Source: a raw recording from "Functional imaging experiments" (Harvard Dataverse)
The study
Two-photon imaging of one mushroom body output neuron type (MBON03, MBON04 or MBON22) in 27 head-fixed flies on an air-supported ball, each recorded in five 5-min trials: alone, before, during, and 1 h and 2 h after a second fly entered.

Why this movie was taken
One recording of many, not chosen for what it shows. It is trial 3 for an adult female, single-housed (inferred from the label "iso"), with a second fly just let into the arena. The alone trial is this fly's control. MBON22 (MBON-calyx) neurites express GCaMP6s and tdTomato. Single plane, three panels of one field: top, green GCaMP6s (calcium); middle, GCaMP6s dF/F, black (0 or less) to pale yellow (5.5 or more), F0 being each pixel's 20th percentile in this movie; bottom, magenta tdTomato, calcium-insensitive. 300 frames, 1.00 s apart, 0 to 300.6 s from scan start, each averaging 8 raw frames; 0.386 µm/pixel, orientation unknown. Aligned on tdTomato and smoothed; exposed edges filled by reflection. Contrast is set per movie. Focal drift, deformation and bleaching are uncorrected, so changes shared with tdTomato may not be calcium. The authors excluded the first minute because scan onset appeared to affect fluorescence. No timed stimulus; walking and encounters are not shown.

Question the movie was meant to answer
Does calcium in MBON22 neurites change during this trial, and if so when and where?

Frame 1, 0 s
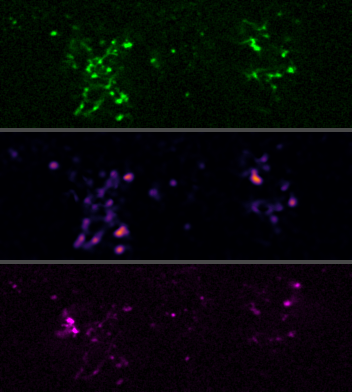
These are neurites of MBON22, an output neuron of the fly's mushroom body. In other work, its dendrites spread through the calyx, the posterior pedunculus and the lateral horn, and its terminals project to the crepine of both hemispheres (PMC4273437). In the calyx, projection neurons deliver mainly olfactory input to Kenyon cell claws, so MBON22 can sample activity close to the mushroom body's input stage. Synaptic drive or firing should let calcium in, making GCaMP6s brighten within a fraction of a second and decay over about a second or more, while tdTomato should not respond. The experiment asks whether this calcium changes while a single-housed female shares her arena with a newly admitted fly, whose odor, movement or touch could engage the circuit, as could her own walking.

The plane cuts two groups of beaded branches, with isolated swellings between them. The groups' centers are only about 62 µm apart, which fits bilateral terminals flanking the midline better than dendrites in the two widely spaced calyces, though the imaged region is not stated. At scan onset many neurites already sit above their own low level for this movie: dF/F is highest in a few swellings at the edges of both groups and modest along the connecting branches. The brightest tdTomato patches, at the outer edge of each group, show little dF/F. Calcium may therefore be elevated, but scan onset or later focal drift and bleaching could also explain this, so it cannot yet be called a social response.

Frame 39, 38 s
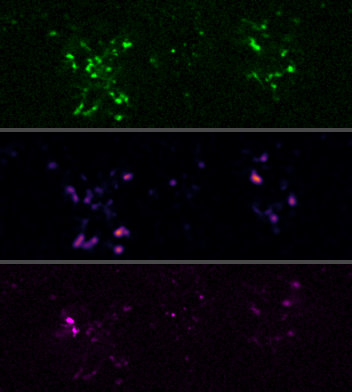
MBON22 shows no clear arbor-wide calcium transient in this interval; much of the change is probably the brain shifting through the focal plane. Signal holds until about 25 s. By 32 s the connecting branches of the left group fade, some isolated swellings between and beside the groups dim, and another near the midline appears. tdTomato, which cannot report calcium, loses and gains many of the same structures, so different neurites are probably being sampled. The strongest swellings at the edges of both groups stay high throughout, so they show no discrete response.

The tdTomato-bright sites behave differently, and do so on both sides. In the patch beside the left group and in the outer sites of the right group, GCaMP6s climbs over the first 10 s to two or three times its starting level relative to tdTomato, is highest around 20 to 30 s and then eases. Two hemispheres rising together without tdTomato makes a calcium increase likelier than depth alone. All of this falls within the excluded first minute, however, and these sites also rise at scan onset when this fly is alone, so scanning rather than the second fly probably drives it.

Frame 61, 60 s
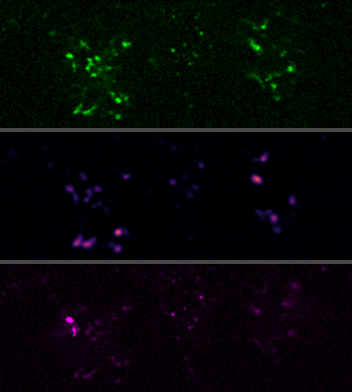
MBON22 again shows no convincing calcium transient in its strongest swellings. From 38 to 56 s those at the edges of both groups stay well above F0, and the connecting branches only flicker, slightly fainter at 42 s and fuller at 45 s. GCaMP6s decays over a second or so, so a signal held this long would need continuing synaptic input or tonic firing. More simply, these swellings may leave the plane or bleach later, which would set a low F0.

Between 56 and 60 s the sampled neurites change. Thin branches in the left group and its upper inner swelling fade, puncta appear near the midline, and the lower branch of the right group extends. tdTomato gains the same midline puncta and loses sharpness in its right-hand patches, so the brain probably moved in depth.

The tdTomato-bright patch beside the left group swells modestly in GCaMP6s, by roughly a quarter relative to its tdTomato around 50 to 56 s, and settles by 60 s. The right group's outer sites show only a brief rise near 50 s, so a small calcium change is possible, but it is weak.

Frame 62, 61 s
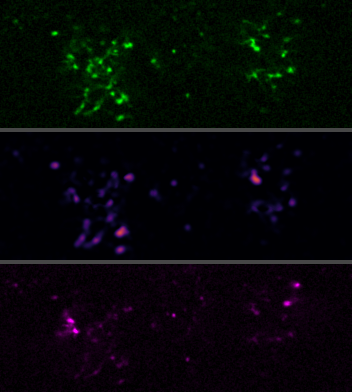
MBON22 is not clearly taking up calcium here; the imaged plane has probably snapped back to a depth close to the one sampled before 60 s. Within one second the left group's thin connecting branches and upper inner swelling regain GCaMP6s signal, isolated swellings reappear beside and between the groups, and several midline puncta fade. tdTomato follows the same pattern, regaining the isolated swellings and sharp right-hand patches while losing midline puncta, as expected if different neurites enter focus. This reversal strengthens the earlier reading of movement in depth. A brief brain displacement, perhaps from the fly's own body movement, could do this, but her behavior is not shown.

GCaMP6s can also rise this fast, so a small calcium increase in the refilled branches may be hidden beneath the shift. The strongest swellings, at the left group's lower edge and the right group's inner edge, stay high across the shift, giving no sign of a new response.

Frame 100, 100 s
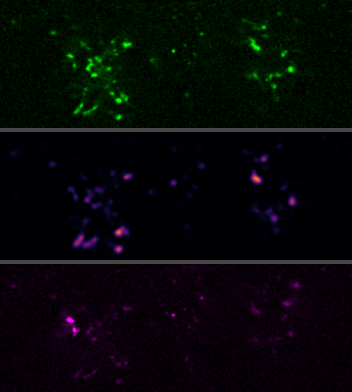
MBON22 still shows no arbor-wide calcium rise, now past the excluded first minute. The brain makes several short excursions through focus, near 76, 85 and 93 s, each lasting a few seconds. At each one the left group's connecting branches and the isolated swelling beside it appear, and between them midline puncta return. tdTomato follows, its right-hand patches sharpening and blurring in step. Repeated body or gut movements could displace the brain this way, but that is a guess.

Across these shifts the tdTomato-bright sites change more slowly than focus does. The patch beside the left group carries high GCaMP6s signal from 64 to 74 s, drops by about 80 s and reaches less than half by 97 s, with a slight upturn by 100 s; its tdTomato scarcely changes. The right group's outer sites fall with it. It is also dimmer at 100 s than at 74 s, when the sampled neurites look alike. A fall in calcium shared by these sites in both hemispheres therefore explains the change better than depth. The strongest swellings stay high throughout.

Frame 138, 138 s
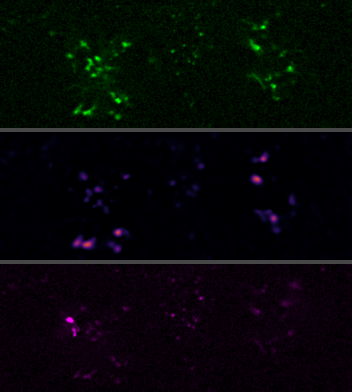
The tdTomato-bright sites of both groups now show the clearest calcium event so far, although the rest of MBON22's arbor does not join in. In the patch beside the left group, GCaMP6s roughly doubles within about 2 s, from 99.5 to 101.5 s, while its tdTomato hardly changes. The right group's outer sites double with it, and both sides keep most of the gain to about 113 s. They then decline in steps to their lowest level near 139 s. GCaMP6s can rise this fast, but it decays in a second or so, so the long plateau and slow fall imply sustained, gradually weakening drive rather than one brief input.

Focus swings back and forth meanwhile: midline puncta are prominent at 113, 119 and 138 s and sparser at 106, 125 and 132 s. Depth does not explain the event, because the patch is brighter at 106 than at 132 s, and much brighter at 113 than at 138 s, although neighboring neurites look alike within each pair.

The swellings at the left group's lower edge, by contrast, brighten or dim with focal swings and keep a steady ratio to tdTomato. The trigger is unseen. Similar shared changes occur when this fly is alone, so the second fly need not be the cause.

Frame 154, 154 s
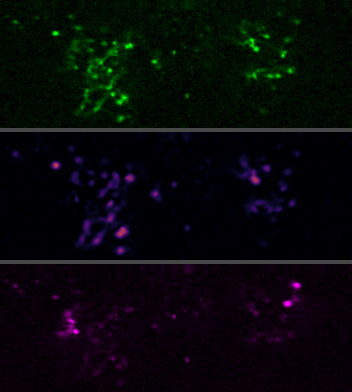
MBON22 shows no convincing calcium change here; two excursions of the brain through focus explain most of what differs. The sampled neurites are nearly the same at 138, 141, 146, 149 and 151 s, and across these matched views the strongest swellings in both groups hold steady GCaMP6s signal. Tonic calcium could persist like this, but nothing suggests a discrete response, although transients between the sampled moments could be missed.

At 143 s, briefly, and more fully at 154 s, the left group's connecting branches and the isolated swellings beside it appear while the midline puncta thin out. tdTomato sharpens in the right-hand patches and spreads in the patch beside the left group, so depth has changed. High dF/F therefore need not mean high calcium: it can mark neurites absent from the plane when their F0 was set.

The tdTomato-bright patch beside the left group stays low in GCaMP6s through 151 s and shows only faint dF/F at 154 s, so its local rise has not recurred.

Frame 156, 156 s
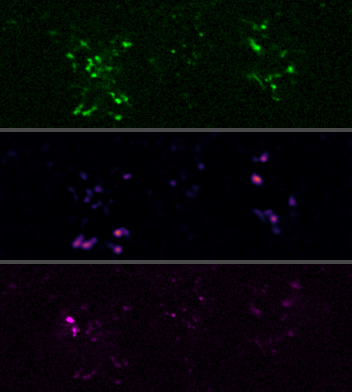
MBON22 shows no clear calcium response here; the brain has probably moved quickly back through focus, ending the excursion seen at 154 s. Within one second the left group's connecting branches and the isolated swellings beside and between the groups fade, while midline puncta return; by 156 s this has gone only slightly further. GCaMP6s could lose some signal that fast as calcium is cleared, but tdTomato loses the sharp right-hand patches and gains the same midline puncta, so different neurites are being sampled.

The left group's lowest branches now show higher dF/F, but their tdTomato sharpens too, so that is not good evidence of calcium entry. In the right group, a small upper swelling gains GCaMP6s signal with little tdTomato to compare, leaving calcium or depth possible. The tdTomato-bright patch condenses into compact spots with only faint dF/F, so its earlier local rise has not returned.

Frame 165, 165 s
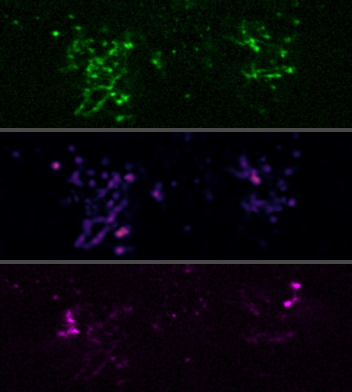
MBON22 shows no separable calcium response here; the brain probably makes a small excursion through focus, returns, then makes a larger one. Its neurites look almost the same at 156, 157, 162 and 163 s, and at these matched depths the strongest swellings hold similar GCaMP6s signal, again suggesting steady calcium.

At 159 s the left group's connecting branches begin to fill and the isolated swelling beside it appears, largely reversing by 162 s. Between 163 and 165 s these branches fill far more, joined by the swelling between the groups and the right group's fine branches. tdTomato follows in step, its right-hand patches sharpening partly, then strongly, so deeper or shallower neurites are entering the plane. Added calcium in the newly sampled branches cannot be excluded.

The right group's small upper swelling, left open at 156 s, fades and returns with these shifts, favoring depth. The tdTomato-bright patch spreads at 165 s with only faint dF/F, so its local rise has not recurred.

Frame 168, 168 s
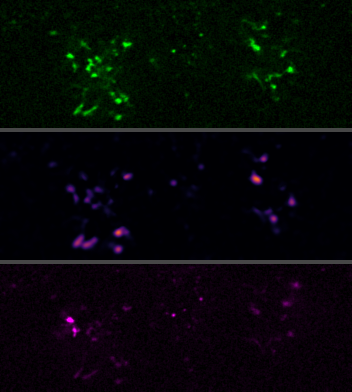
MBON22 shows no arbor-wide calcium response here. The brain probably drops back through focus within one second, ending the excursion seen at 165 s, and then holds nearly still. By 166 s the left group's connecting branches and the isolated swellings beside and between the groups have faded, while its lowest branches brighten and condense. tdTomato changes with them, losing its sharp right-hand patches and gaining midline puncta, so these are mostly different neurites in the plane. From 166 to 168 s the strongest swellings in both groups hold steady, again without a discrete response.

The exception is the set of tdTomato-bright sites. In the patch beside the left group GCaMP6s climbs by about half relative to tdTomato from 166 to 168 s, and the right group's outer sites rise by about a quarter, while neighboring neurites barely change. Because both sides rise together, a modest calcium increase is likelier than residual settling in depth. It is smaller than the rise near 101 s, and its cause is unseen.

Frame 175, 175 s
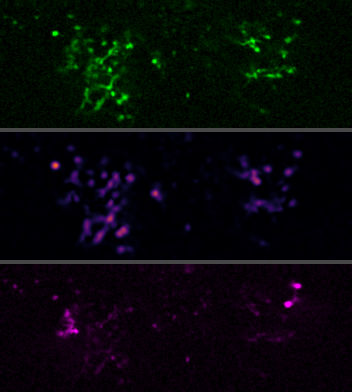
MBON22's main arbor shows no discrete calcium response here: its neurites hold steady until about 173 s, then the brain probably swings through focus again. From 168 to 173 s, at nearly constant depth, the strongest swellings in both groups keep almost the same GCaMP6s signal, the clearest sign so far that their calcium is stable over several seconds.

The tdTomato-bright sites keep the rise that began near 166 s. The left patch's two spots, and the right group's outer sites, remain well above their level at 150 to 163 s through 173 s, at steady tdTomato. That persistence favors a sustained, moderate calcium increase shared by the two sides, still below the level reached near 102 s.

At 174 s the isolated swelling beside the left group begins to reappear, and by 175 s the connecting branches fill and the swelling between the groups returns. tdTomato follows closely, with sharp right-hand patches, fewer midline puncta and a spread left patch. Added calcium could be hidden in these branches. Similar large excursions near 154 and 165 s hint at a recurrent body movement, perhaps gut or postural, but that is a guess.

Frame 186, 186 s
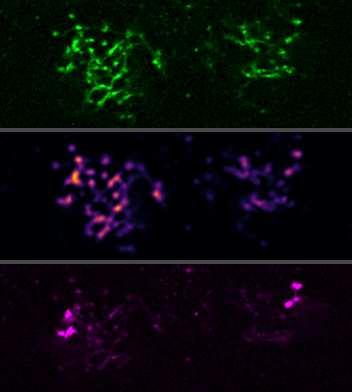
MBON22 shows no separable calcium response here, although more of the left arbor lights up than in earlier views; the brain has probably moved further along the excursion begun at 175 s. After a brief partial return at 177 s, the left group's branches fill by 181 s, ease slightly at 182 s and are fullest at 186 s. Neighbors change in opposite directions, the outlying swelling beside this group dimming as nearby branches brighten. tdTomato also gains these branches and a strand joining the right-hand patches. A calcium rise could still add to the signal in the left branches.

The tdTomato-bright patch gains GCaMP6s signal, notably by 186 s, but its tdTomato brightens and condenses too, so this rise is weaker evidence than the one near 106 s.

The new depth exposes a thin neurite leading from the left group to the swelling between the groups. That swelling, earlier called isolated, is therefore probably a varicosity on a left-group branch.

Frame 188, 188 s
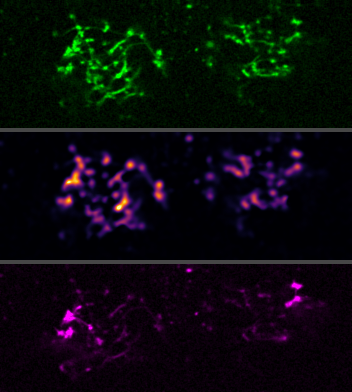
MBON22 shows no separable calcium response here, although some neurites in both groups reach higher dF/F; the brain has probably moved further through the plane, slowly to 187 s and then more sharply. The inner left branch, the patch beside the left group and the upper lobe of the varicosity between the groups brighten, while the left group's lowest branches fade and rearrange. In the right group, upper branches brighten and the lower row re-forms as a loop, with two spots appearing on its midline side. An arbor-wide calcium rise should not redraw branches or dim some of them, but a smaller rise could still add to the bright sites.

tdTomato also gains new structures, including a beaded neurite running from the tdTomato-bright patch into the left group. The patch may therefore be continuous with a process there. The beads do carry GCaMP6s, but several-fold less relative to tdTomato than the varicosity does. Their low dF/F is partly a baseline effect, since another GCaMP6s-bright neurite lay over part of this path earlier and raised F0. The low ratio could reflect low calcium, little GCaMP6s expression or another cell.

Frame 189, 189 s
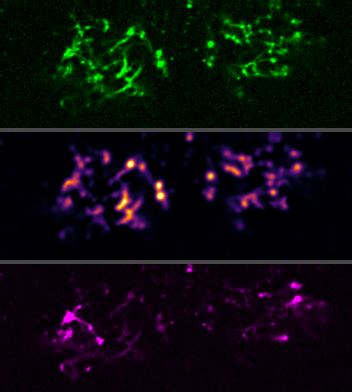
MBON22 shows no separable calcium response; its neurites are still moving through the plane. Within one second both lobes of the varicosity between the groups, the left group's upper inner swelling and the two spots on the right group's midline side reach higher dF/F. Brightening on both sides could reflect shared synaptic drive. However, tdTomato rises by at least as large a fraction in the varicosity and the inner swelling, and about doubles in the upper midline-side spot, so depth is enough to explain the gain.

Other neurites change differently: the left group's lower branches redraw into a fork, the right group's lower loop gives way to a slanting branch, and the lower part of the tdTomato-bright patch loses GCaMP6s signal. tdTomato shows the same fork and slanting branch, and the patch's lower part dims, so new depths are being sampled.

The beaded neurite from the patch is now more continuous in tdTomato, supporting its link to the left group. Its beads gain GCaMP6s as they sharpen, the farthest one about doubling and reaching clear dF/F, so this neurite does carry the indicator.

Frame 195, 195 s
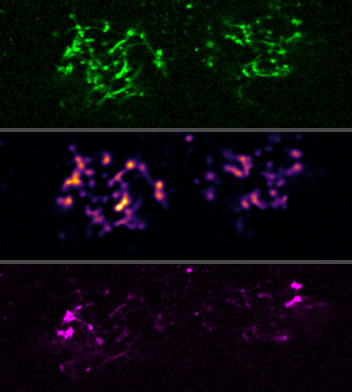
MBON22 shows no separable calcium response here; the brain probably eases back through focus, slowly until about 193 s and then faster by 195 s. The varicosity between the groups, the left group's upper inner swelling and the midline-side spots stay bright, with small flickers, for several seconds, then dim most clearly from 194 to 195 s. A brief calcium transient should have decayed sooner, although sustained drive could hold it. The right group's lower loop returns as the left group's fork breaks up, and tdTomato shows the same redrawing while weakening in the varicosity and spots. The shared gain raised at 189 s therefore now looks mainly like depth.

The tdTomato-bright patch regains GCaMP6s signal by 195 s. Its lower part also strengthens in tdTomato, but its upper part does not, so a small local calcium rise remains possible. The beaded neurite leaving it loses continuity, as expected if it slips out of the plane.

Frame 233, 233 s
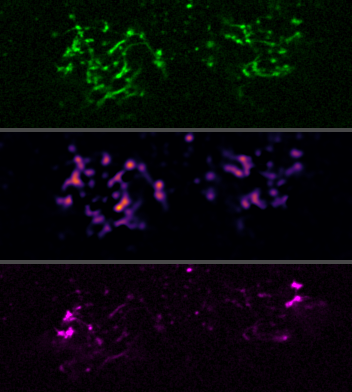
The tdTomato-bright sites of both groups probably carry a shared, transient calcium rise in this interval, while MBON22's other neurites mainly follow the brain's swings through focus. Relative to tdTomato, GCaMP6s in the patch beside the left group and in the right group's outer sites climbs from about 206 s to a peak near 225 to 227 s, up by a third to a half, and has largely fallen again by 233 s. At 227 s the patch's lower spot is bright and its tdTomato outline condenses, but the right group's outermost site rises without gaining tdTomato, so depth is not a sufficient cause.

The varicosity between the groups, the left group's upper inner swelling and the upper midline-side spot brighten together at 208 and 220 s, easing at 214 s. Their pairing would fit shared drive, but tdTomato strengthens along the beaded neurite and in the right group's lower patch both times, favoring depth. At 227 s the plane goes the other way: these sites dim, and the beaded neurite fades.

By 233 s the branch pattern closely matches 195 s, with GCaMP6s weaker at the inner sites by almost a fifth. tdTomato there is weaker by the same fraction, so bleaching or imperfect refocusing explains this without a drop in tonic calcium.

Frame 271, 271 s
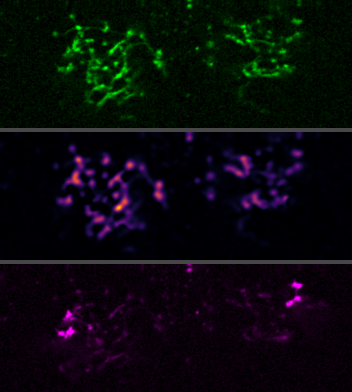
The tdTomato-bright sites show another calcium rise on both sides, against continued swings of the brain through focus. From about 254 s the patch beside the left group and the right group's outer sites gain GCaMP6s relative to tdTomato, peak around 258 s and stay raised until about 265 s, so the rise lasts roughly 10 s. The varicosity between the groups barely changes. By 271 s the branch pattern and tdTomato closely resemble 258 s, yet the right outer sites have lost more than a third of their GCaMP6s signal and the left patch about a quarter, so depth alone does not explain the rise. Drive shared by these sites across the hemispheres is a plausible guess. Diffuse background brightens briefly in both channels near 254 to 256 s, perhaps from a body movement, and the trigger is unseen.

The other changes look like depth. The varicosity and inner left swellings brighten at 239 and 246 s as the beaded neurite returns in tdTomato, then fade with it. By 265 s most inner sites dim while lower left branches emerge, partly reversing by 271 s.

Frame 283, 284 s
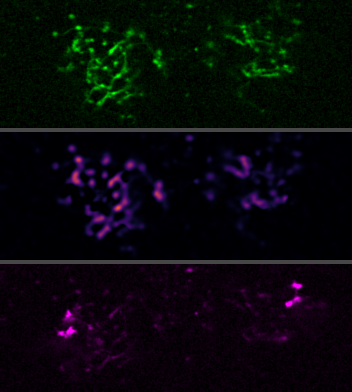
The tdTomato-bright sites of both groups lose calcium across this interval, while MBON22's inner sites brighten and dim with the brain's rocking through focus. In the right group's outer sites GCaMP6s falls to roughly half by 279 to 284 s, with tdTomato nearly unchanged, and the patch beside the left group falls with them. The decline carries on through the focal swings rather than following them, so reduced drive to these sites is likelier than depth. It is steady over about 10 s, longer than GCaMP6s needs to decay after a single event.

Elsewhere, GCaMP6s dips at 275 s, recovers by 277 s, peaks at 279 s in the varicosity, the left group's inner swellings and the midline-side spots, then falls through 281 to 284 s. Shared synaptic drive could produce such a rise and decay. However, tdTomato regains the beaded neurite at 279 s and loses it by 284 s, while faint puncta below the left group vanish and return, so the depth changed. The ratio of GCaMP6s to tdTomato at the inner left sites and varicosity stays nearly flat, supporting that reading.

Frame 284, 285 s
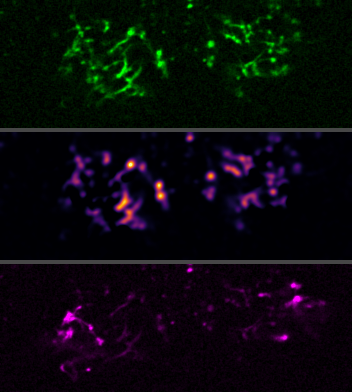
MBON22 shows no separable calcium rise here, although several sites brighten sharply; the brain has probably jumped through focus within one second, back to a depth close to the one sampled at 189 s. The same sites gain GCaMP6s signal as then: both lobes of the varicosity between the groups, the left group's upper inner swelling and the midline-side spots. tdTomato also strengthens in the varicosity and the spots, and regains the beaded neurite, the left group's fork and the right group's slanting branch, so the plane now cuts different neurites.

This matched view shows what differs from 189 s. The inner sites keep about nine tenths of their earlier GCaMP6s signal. The tdTomato-bright sites keep much less: the left patch and the right group's lower patch about half, the right group's outer sites about a third, although tdTomato in the two right-hand regions is little changed. The beaded neurite has also lost about half its GCaMP6s, more than its tdTomato has fallen. Depth cannot easily spare one set and dim the other on both sides, so these tdTomato-bright neurites probably hold less calcium now, consistent with the fall since 258 s.

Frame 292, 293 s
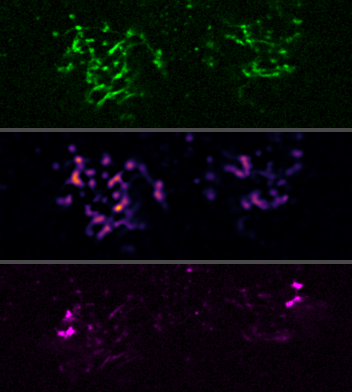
MBON22's inner neurites show no separable calcium response here; the brain probably eases back through focus, undoing the jump at 285 s over several seconds. The varicosity between the groups, the left group's upper inner swelling and the midline-side spots lose GCaMP6s signal by 288 to 289 s, recover partly at 290 s, then dim further by 293 s. A fading calcium transient could last this long, but tdTomato loses the beaded neurite in step, and the right group's slanting branch is replaced by a lower loop, so different neurites are entering the plane.

Outer sites move the other way. The outermost left branch brightens by 288 to 289 s and stays high. The tdTomato-bright patch below it and the right group's upper outer edge gain modest GCaMP6s by 293 s, also relative to tdTomato, so some calcium may be returning after the fall. tdTomato also condenses into compact spots at these sites, so depth contributes, and they stay well below their 258 s level.

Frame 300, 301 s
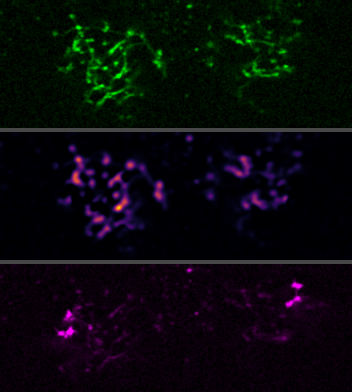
MBON22's inner arbor ends the trial with no separable calcium response; the brain probably makes one more quick excursion through focus. After a slight dip at 294 s, the varicosity between the groups, the left group's inner swellings and the midline-side spots brighten sharply by 296 s, hold to about 297 s, then fade gradually to near their 293 s level by 301 s. That fast rise and slower fall resemble a calcium transient. But tdTomato gains the beaded neurite and the right group's lower patch in step, then loses the neurite, while the outermost left branch dims as inner sites peak. A smaller rise could still be hidden.

At 301 s the branches closely match 293 s, with somewhat less GCaMP6s in the tdTomato-bright outer sites and little change in their tdTomato. These sites therefore finish low, the right ones at less than half their 258 s level relative to tdTomato.

Across the trial, the tdTomato-bright sites of both hemispheres rise and fall together, most sharply near 101 s and again before the long fall from about 258 s. Their shared changes are the best evidence for calcium here, without a known social trigger.

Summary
MBON22 is an output neuron whose dendrites, in other work, collect input in the calyx and lateral horn and whose terminals reach the crepine on both sides (PMC4273437). The two groups here lie about 62 µm apart, so they are probably bilateral terminals near the midline, though the region is not stated. Most of the arbor showed no separable calcium response. The brain moved repeatedly through the single focal plane and, between 175 and 189 s, settled at a new depth with a fuller arbor that lasted to the end. Neurites new to the plane reach high dF/F because F0 was set when they were absent, so the brighter late arbor is not evidence of more calcium. The inner sites kept a steady ratio of GCaMP6s to tdTomato, varying by about 7% after the first minute. The tdTomato-bright sites at the outer edge of both groups did change. Their GCaMP6s doubled within about 2 s near 101 s, declined to a low near 139 s, rose modestly from about 166 s and peaked again near 226 and 258 s. By 280 to 285 s, the right outer sites had fallen to less than half their 258 s level.

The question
Calcium probably did change, at the tdTomato-bright outer sites of both hemispheres and not across the whole arbor. The two sides rise and fall together (correlation about 0.9 from 60 to 174 s), while the inner sites do not follow. Depth does not account for this: at matched depths near 189 and 285 s, the inner sites keep about nine tenths of their GCaMP6s, but the right outer sites only about a third, with little loss of tdTomato. The link to the second fly fails a simple test. The same sites fluctuate together, by a similar amount, when this fly is alone and when the second fly is out of sight. Without behavior, no change can be tied to the encounter. Small responses in the inner arbor could still be hidden by movement.

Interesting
1. The outer sites in both hemispheres share slow changes lasting 10 to 40 s, with a fast onset near 101 s. They may report an internal or motor state, such as walking or arousal, reaching both sides through shared input or a bilateral neuron. Confidence is moderate that calcium changes and low for its cause. Simultaneous walking and grooming records, with volumetric imaging, could test it.

2. These sites and the connected beaded neurite have several-fold less GCaMP6s relative to tdTomato than the other neurites, and their calcium is independent of the rest. They may belong to another cell labeled by the same driver, or to a separate compartment of MBON22. Single-cell labeling and antibody staining for both proteins would separate identity from expression; imaging both sets during odor would test function.

3. Before 175 s the brain's excursions recur at intervals mostly of 5 to 15 s, with one quiet stretch of about 30 s, so they are frequent but not clock-like. Gut, postural or proboscis movements are possible sources. Depth measured from tdTomato volumes, with video of the proboscis, abdomen and legs, could identify them.

4. The shared changes are smaller in this fly's trials 1 and 2 h after the second fly entered (about 11 to 15% of the mean, against 17 to 30% before it entered). With one fly and different focal depths this is only a lead. Repeating it across flies, with a control left alone for 2 h, could test whether company or time steadies these sites.

